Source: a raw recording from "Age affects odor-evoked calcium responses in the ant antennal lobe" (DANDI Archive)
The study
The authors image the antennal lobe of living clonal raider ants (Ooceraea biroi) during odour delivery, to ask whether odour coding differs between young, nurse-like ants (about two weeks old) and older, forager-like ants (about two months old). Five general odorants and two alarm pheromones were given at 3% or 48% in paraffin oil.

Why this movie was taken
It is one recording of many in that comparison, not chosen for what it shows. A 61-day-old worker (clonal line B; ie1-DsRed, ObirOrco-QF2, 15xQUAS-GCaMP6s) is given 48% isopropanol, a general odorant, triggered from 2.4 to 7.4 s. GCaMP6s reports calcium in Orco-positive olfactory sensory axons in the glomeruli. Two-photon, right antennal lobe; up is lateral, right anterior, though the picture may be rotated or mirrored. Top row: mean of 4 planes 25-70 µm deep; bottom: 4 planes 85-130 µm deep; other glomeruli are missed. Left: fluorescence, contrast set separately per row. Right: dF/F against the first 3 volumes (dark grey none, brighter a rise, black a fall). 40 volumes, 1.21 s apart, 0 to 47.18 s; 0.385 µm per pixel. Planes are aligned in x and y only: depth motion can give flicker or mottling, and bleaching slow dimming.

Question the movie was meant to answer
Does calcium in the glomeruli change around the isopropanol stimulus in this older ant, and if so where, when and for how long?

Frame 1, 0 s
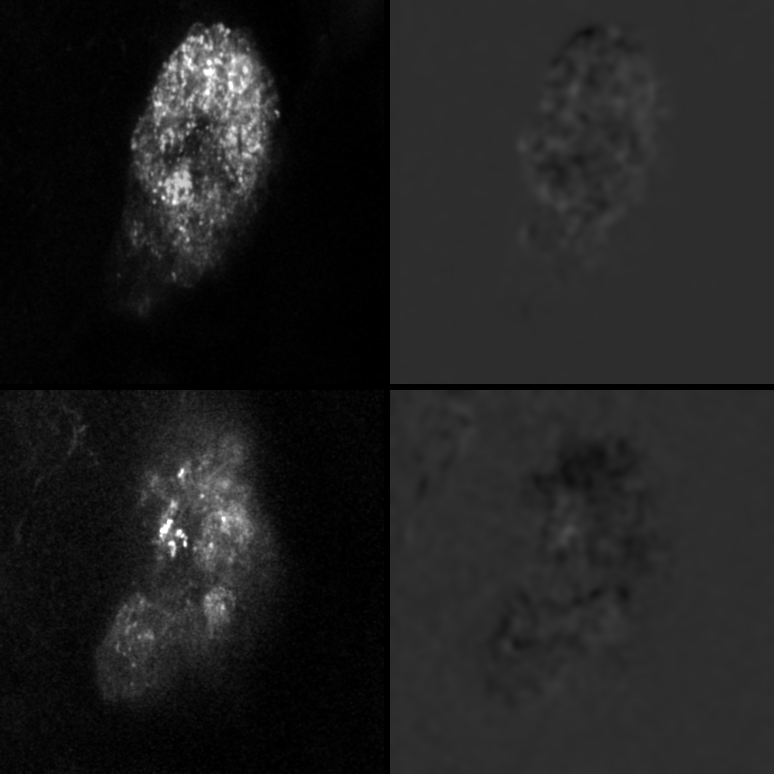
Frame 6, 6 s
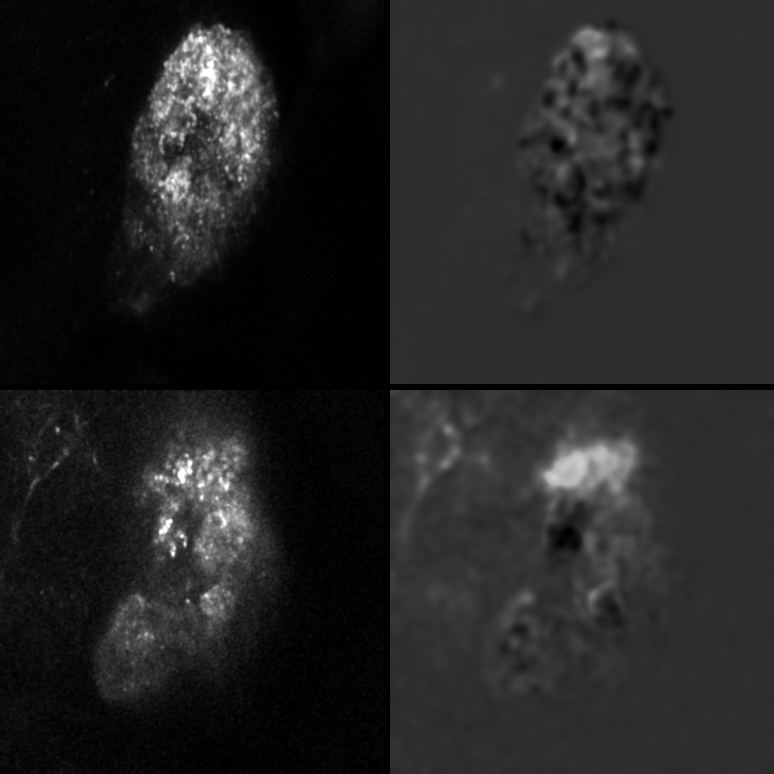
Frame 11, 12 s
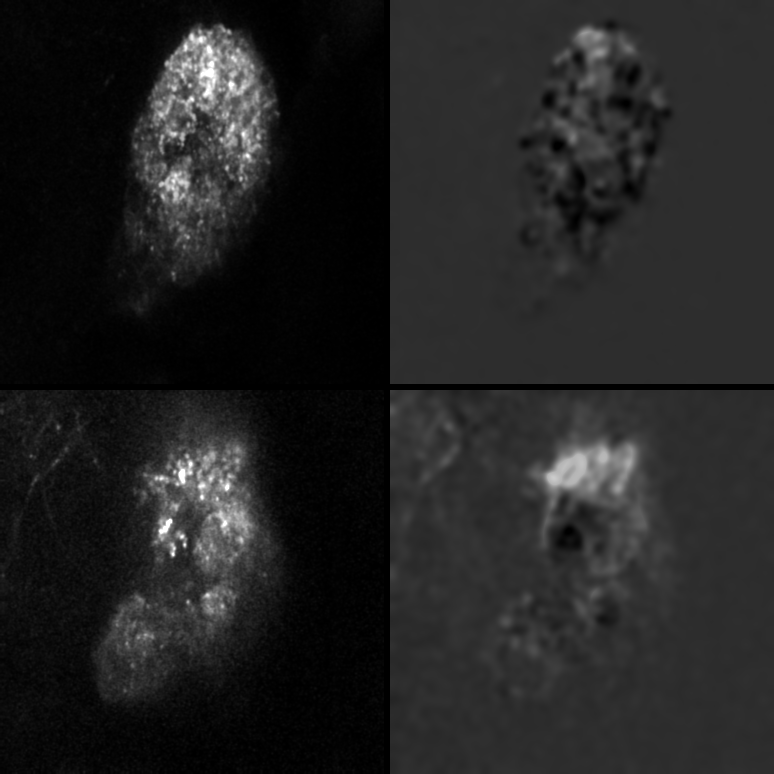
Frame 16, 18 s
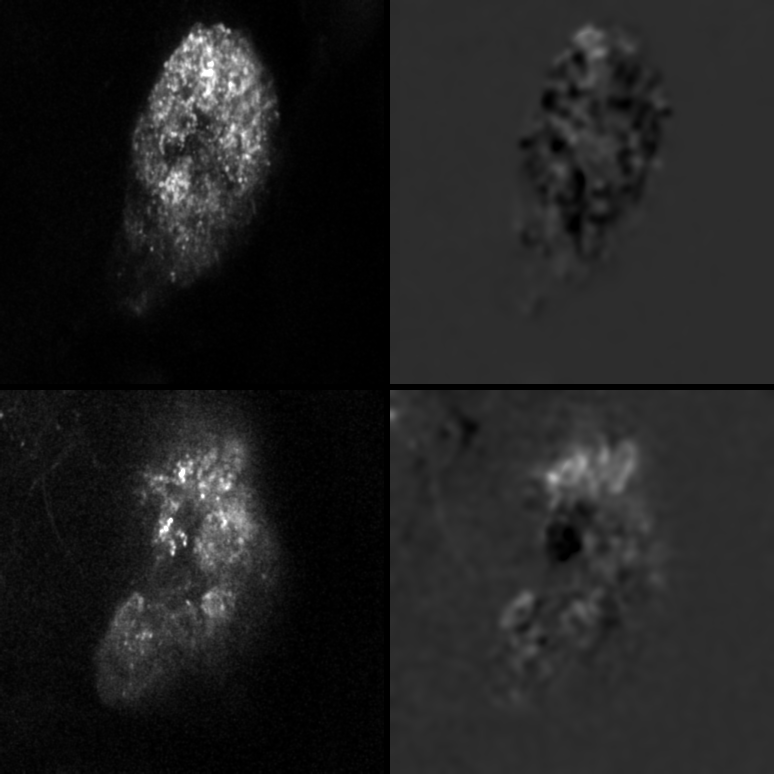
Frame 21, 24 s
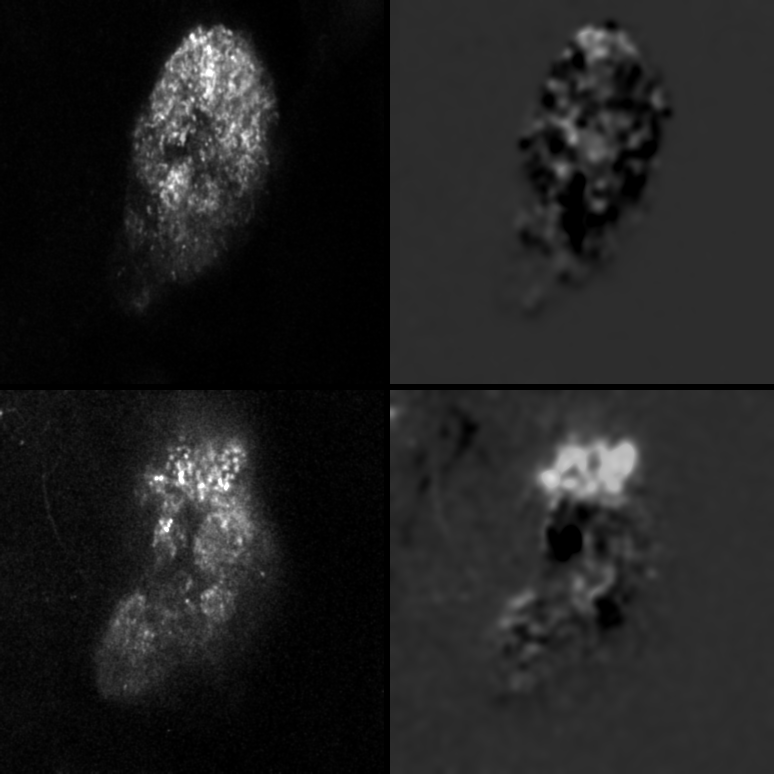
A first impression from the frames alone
Fibres outside the lobe give the clearest odour-timed calcium rise. Several beads and branches brighten together at 5 s, one volume before the large mottling of the lobe. They are still bright at 10 s, when the lobe briefly returns close to its starting depth, and they fade by about 13-14 s. A focus change should have reversed at 10 s, so calcium entry and clearance fit better. The driver should label Orco-positive neurons, but these processes lie outside the sampled glomeruli. They may be sensory axons that bypass the lobe, a nerve entering from another appendage, or off-target expression (all inference). Stimulus air flow or movement could also drive them instead of isopropanol.

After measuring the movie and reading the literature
Nerve fibres outside ant smell centre respond too
In five of six recordings from four ants, brain tissue just outside the main smell centre brightened abruptly around the time of an odour puff, in one recording along clearly visible beaded fibres, although the ants were engineered to glow only in smell-sensing nerve cells; whether the odour itself was the cause was not tested.

Three tests the claim needs could not be run: single planes, solvent or air trials, and tracing the fibres. One that could be run, a blind test of fibres in the other movies, came out against a general fibre-level claim: it passed in 1 of 6 movies.

These ants carry a calcium reporter meant for odour-sensing neurons, whose axons end in the antennal lobe. In the main movie, beaded fibres outside the lobe do brighten at 4.84 s. Of 14 structures chosen before the odour, 10 rose, and their median beat all 27 later windows. They were already faintly visible.

What repeats is broader: mean light of the tissue posterior-lateral to the lobe makes its largest step of the recording in that same volume in 5 of 6 movies, in all four ants. The pheromone trial of the first ant is weak. In the other movies, structures visible before the odour rise and fall in mixed numbers. So the repeated signal is regional, with fibres shown blind in one movie and picked by eye in two more ants.

Each row is the mean of four planes 15 µm apart, aligned only sideways. A thin fibre can therefore appear simply by entering a plane, and late in the main movie one does. Could movement at the puff have made the step? In the three movies where other steps moved the lobe as much in both rows, none gave half the rise (0 of 16, 0 of 9, 0 of 14). In the second isopropanol trial and ant C, the lobe moved unusually at that moment, so there was no comparison. Movement is disfavoured, not excluded.

The outside signal ended sooner than the glomerular one in 5 of 5 movies of older ants, judged on frames not used for selection, but not in the young ant (0.51 against 0.12). Drift may add to the difference.

Calcium is the likeliest cause of the brightening; which cells carry it is untested. I lean to central neurons with off-target expression. Orco axons from the mouthparts, known in larvae of this line, remain possible. Two cell bodies measured in the young ant did not respond. Odour as the trigger is also untested: ant B shows a second rise of nearly the same size with no stimulus, which would suit movement or arousal.

The source paper measures only the lobe. The nearest paper I opened, PMC13692247, reports off-target reporter expression in larvae; an adult, stimulus-timed signal outside the lobe is what would be new. The paper introducing the line could not be opened.

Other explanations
1. Depth or focus motion, possibly locked to the puff (about 15%). For: unusual lobe movement at that step in 2 movies, and baseline-chosen fibres in ant C rise and fall about equally. Against: 0 of 16, 0 of 9 and 0 of 14 equal-motion steps in the other three.
2. Scattered light from the lobe (about 3%). Against: flat lobe mean in ant C, and rises that peak away from the lobe. Dim background also rises, so diffuse out-of-focus signal contributes.
3. Identity: Orco axons bypassing the lobe or from mouthparts (about 25%). Known in larvae of this line and a mosquito; position and kinetics differ here.
4. Glia or other cells (about 10%): not excluded.
5. Cause: valve, air flow, movement or arousal rather than odour (about 45%). For: ant B has a second rise with no stimulus, 1.71 against 1.90. Against a fixed valve response: the weak pheromone trial, though it sampled slightly different tissue.

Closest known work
Nearest opened: PMC13692247 (by keyword). Same: the Orco-GCaMP line; off-target or leaky expression and Orco axons reaching the brain by another route. Differs: larvae, anatomy only, off-target cells peripheral. Left as new: a stimulus-timed signal outside the lobe in adults.
PMC11265976 (opened): same recordings, lobe only.
PMC5063964 (opened by keyword): Orco neurons in Anopheles reach the suboesophageal zone; anatomy.
PMC4331282 (opened by keyword): odour raises calcium in Drosophila octopaminergic terminals in the visual system; named cells, other species.
PMC13733831 (opened, abstract only, no match).
PMC6336243, PMC9142144: search results only, not opened.
Hart et al. 2023 (Cell), which introduced the line: not in the open collection, so it may already describe this.

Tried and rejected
Went against the reading: blind fibre test fails in 5 of 5 other movies and in the main movie's top row. In ant C, one eye-picked beaded fibre rose to 1.9-2.7 while a straight neighbour stayed at 0.6-0.9; since blind picks there split up and down, this pair no longer excludes focus, and my earlier use of it was too strong. The shorter outside signal is absent in the young ant: held-out late/early 0.51 outside against 0.12 in the lobe. Two cell bodies do not respond. The pheromone trial is weak, and in it 8 of 31 equal-motion steps gave at least half of its outside rise.
Rejected: frame-wide gain; 'lobe near baseline proves constant fibre depth' (the fibre area drifts separately); strict precedence over the lobe (1.21 s volumes, summed planes); fibre persistence after 12 s in the main movie.

